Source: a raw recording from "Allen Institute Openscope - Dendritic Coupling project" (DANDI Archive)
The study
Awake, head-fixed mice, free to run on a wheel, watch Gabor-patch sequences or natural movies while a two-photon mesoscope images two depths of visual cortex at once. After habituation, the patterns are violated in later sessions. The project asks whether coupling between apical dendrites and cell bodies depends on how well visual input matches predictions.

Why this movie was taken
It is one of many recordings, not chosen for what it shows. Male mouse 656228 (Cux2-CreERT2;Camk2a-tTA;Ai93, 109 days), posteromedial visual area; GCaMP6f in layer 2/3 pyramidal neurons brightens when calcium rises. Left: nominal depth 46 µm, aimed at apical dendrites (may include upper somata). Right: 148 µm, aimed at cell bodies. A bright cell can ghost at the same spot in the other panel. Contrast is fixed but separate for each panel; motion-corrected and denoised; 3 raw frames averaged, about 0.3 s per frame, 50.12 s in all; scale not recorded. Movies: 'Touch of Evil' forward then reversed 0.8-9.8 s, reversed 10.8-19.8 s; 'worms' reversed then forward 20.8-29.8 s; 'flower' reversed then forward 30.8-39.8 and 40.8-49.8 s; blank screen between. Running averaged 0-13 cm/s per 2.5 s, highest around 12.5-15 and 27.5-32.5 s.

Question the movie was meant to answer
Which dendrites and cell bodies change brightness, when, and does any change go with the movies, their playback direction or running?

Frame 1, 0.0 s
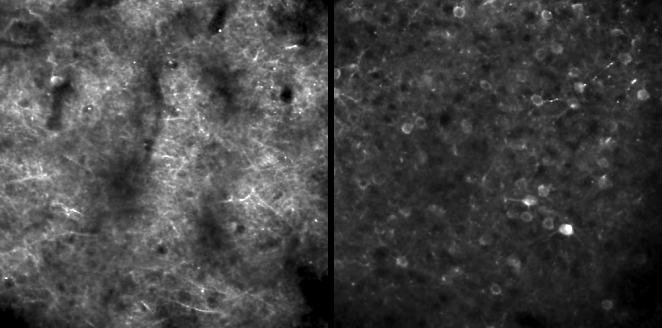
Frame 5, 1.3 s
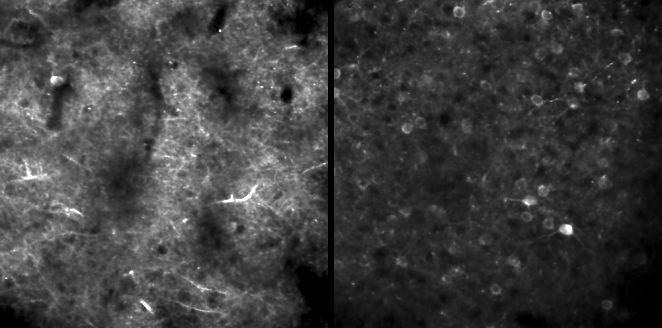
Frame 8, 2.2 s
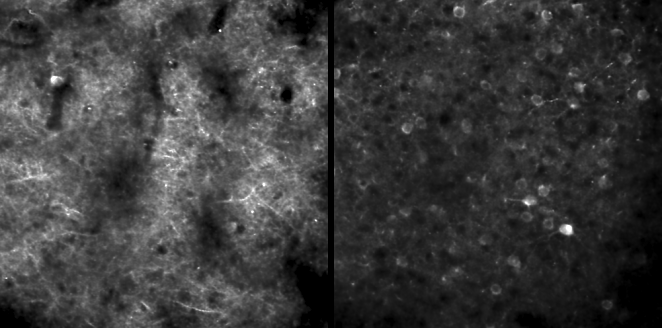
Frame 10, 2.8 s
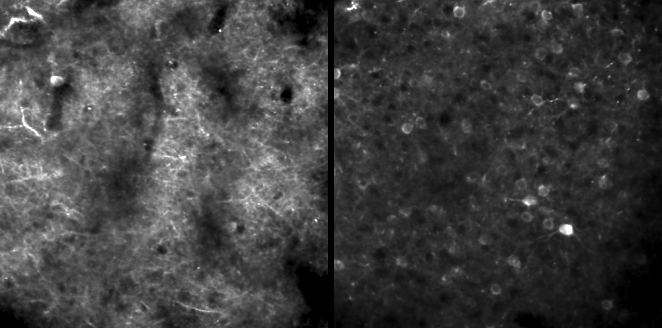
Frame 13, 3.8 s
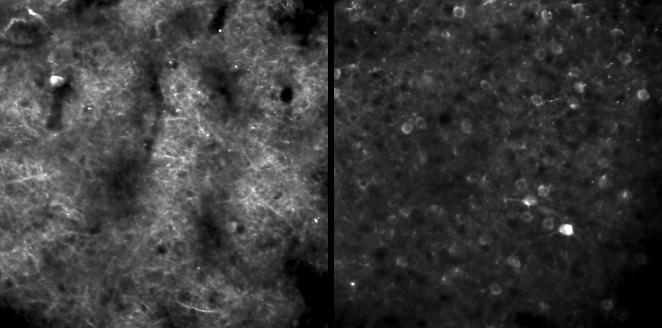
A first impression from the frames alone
Superficial branches spanning almost the whole field fire as one unit three times, with no matching deeper soma. Seen: at least nine pieces light within about a third of a second at 1.3, 24.0 and 30.6 s and fade within about a second. Several were already partly raised at 0.0 s, so the first event may be the second burst of a pair. The third occurs on a blank screen. The pieces extend from one side of the field almost to the other, which sharpens the one-tuft question. Established: a single layer 2/3 tuft has a limited lateral reach, and layer 5 cells should not be labelled in this line. Inference: depending on the unrecorded scale, the group is either one unusually wide tuft whose soma lies off both planes, or several neurons bursting in tight synchrony, which would be the more surprising result.

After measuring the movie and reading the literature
Scattered dendrite pieces flash together, sometimes incompletely
In one mouse, the same thirteen dendrite pieces spread across the upper imaging plane flashed together in four of five events over two days, and in the fifth three of them stayed completely dark.

What could not be tested comes first. No trunk can be traced, the scale is unrecorded, and the incomplete flash happened once. A test of whether the pieces point to a common centre failed: their axes converge no better than random ones (p = 0.61).

The first reader saw bright fragments across the superficial plane flash together three times. The fragments and times are real. Nine pieces correlate with a four-piece core at 0.79-0.95. In the same field four days earlier, these pieces light together twice, 12-13 of 14 active. A day-97 clip contained no such event, and two movies of another mouse showed no comparable group. A diffuse glow low in the field brightens with the pieces and could be an out-of-focus trunk, but this is inference. One wide superficial tuft remains the best reading of the core pieces, at about 0.7.

'One unit three times' does not hold. In the third event 3 of 13 pieces show no signal (2.7, -0.3, 1.9, where 96-141 is expected), while a piece near the left margin keeps about 72% in unclipped pixels. They took part in the other four events. Weakness is not a sufficient explanation: in the first 0.6 s the same three pieces rose while the core was weaker and falling. They may be branches with some local independence, or another cell that is usually synchronous. I cannot separate these.

'No matching deeper soma' also needs care. One deep soma brightens in four of five events, but barely in the first (15 units), and it fires strongly without the tuft. With alignment corrected and background removed, it is the best deep candidate at the edge of chance (0.96 against 0.94); without background removal a nearby site exceeds chance. It may be a synchronous neighbour.

Could processing create this? Images are not projected; they are denoised, averaged over three raw frames, clipped in display and cut from a longer session. Denoising could weaken a brief event, but other pieces in the same event are strong and unclipped pixels agree. Static texture gives no sign of a focus change, without a true control. The excerpt starts mid-activity, so the first event's history is missing. ROIs were chosen at event 2, which favours pieces active then; the other four events were not used for selection.

The nearest paper, PMC6974354, reports global layer 5 tuft events with rare branch-specific ones. PMC8979587 reports branch-selective calcium failure in layer 2/3 cells. What is left is one further example, of modest interest, that the full session could settle.

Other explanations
1) Two or more synchronous neurons, about 0.25 for the core pieces and about 0.4 for ROIs 5, 7 and 14. FOR: those three vanish together in event 3, rise on their own at 0-0.6 s, and load together on a second component (0.35-0.54). A deep soma co-fires in 4 of 5 events. Day-109 core-soma r is 0.60, above all circular shifts (max 0.47). Axes do not converge better than chance. AGAINST: only 3 threshold core peaks on day 109 and 2 on day 105, and ROIs 5, 7 and 14 never fire far from them. On day 105 core-soma r 0.43 is within shifts (max 0.71). The second component is not the same on day 105 (loading correlation 0.44; ROI 5 at 0.02).
2) Deep soma (y163, x268) is the tuft's own soma, about 0.1. FOR: it is the best deep candidate in the corrected five-event search, 0.96 against a null 95th percentile of 0.94 (null maximum 1.12). AGAINST: rise of only 15 in event 1, when the tuft was at its largest, and a large event at frames 102-103 without the tuft.
3) Focus change in running, about 0.1. FOR: high running around event 3. AGAINST: static texture unchanged, ROI 8 bright nearby.
4) Denoising or clipping suppressed a weak event, about 0.1. FOR: denoised frames share information over about 16 displayed frames. AGAINST: ROI 8 is z 40 in the same event; unclipped pixels agree.
5) Layer 5 tuft from leaky labelling, about 0.1. FOR: width. AGAINST: Cux2 line.
6) Crosstalk: disfavoured; no deep structure was found at the positions of the pieces.

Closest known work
Nearest: PMC6974354 (opened at passages). V1 layer 5 tufts fire in highly correlated whole-tuft events (sibling r 0.92); branch-specific events are about 3% and limited to the smallest amplitudes. Same: mostly global events, occasional branch dissociation. Different: layer 5, cells reconstructed; here Cux2 PM, cell identity unproven.
PMC8979587 (opened at passages): in mouse layer 2/3 cells, back-propagating spikes fail to evoke calcium in some branches but not sister branches. Same: labelled cell class, branch split. Different: patched, reconstructed cells; here the silent pieces respond in four other events and may be another cell.
PMC7001879 (opened at passages): tuft-wide layer 1 events in layer 5 and Cux2 barrel cortex; warns a putative tree may be two synchronised neurons. Same ambiguity.
PMC12215560 (opened at passages): broad-tufted cells reside mostly in layer 2 of S1; no width found in the passages read.
PMC10192216, PMC10860604: opened, see above.
Left as new: only this instance, re-found four days apart in PM.

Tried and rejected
Against my reading: axis convergence p = 0.61, so my earlier use of the axis intersection is withdrawn. Five-event deep search: with the superficial-plane alignment the best site scored 1.6 against a null 95th percentile of 1.0, or 1.64 against 1.22, so 'nothing above chance' was wrong. That alignment was poor in the deep plane (r 0.05); the corrected one gives r 0.60. Corrected, without local background removal the best site (y144, x272) scored 1.65 against 1.22 (null maximum 1.46); with removal the best pixel is in the deep soma, 0.96 against 0.94. The three-event search gave 1.9 against 1.9. The site at (147,269) rises in event 2 (37) but only falls at frames 1-9. Day-105 deep coordinates in checks use the poor alignment and are unreliable, including the rejected soma near (y171-177, x80); the day-105 core-soma r comes from the best pixel near the soma and shares this risk.
Other: deep cloud near (y154, x226) flares mainly in event 2, not a trunk. ROI 2 as proof of branch dissociation: rejected; on day 109 it follows the deep soma (weight 0.61) more than the tuft (0.15), on day 105 the tuft (0.63 against 0.32). Amplitude-dependent failure: weakened by frames 1-3. No further weak core events were found to test it. Scale and tuft-width searches gave no number; the last was refused.

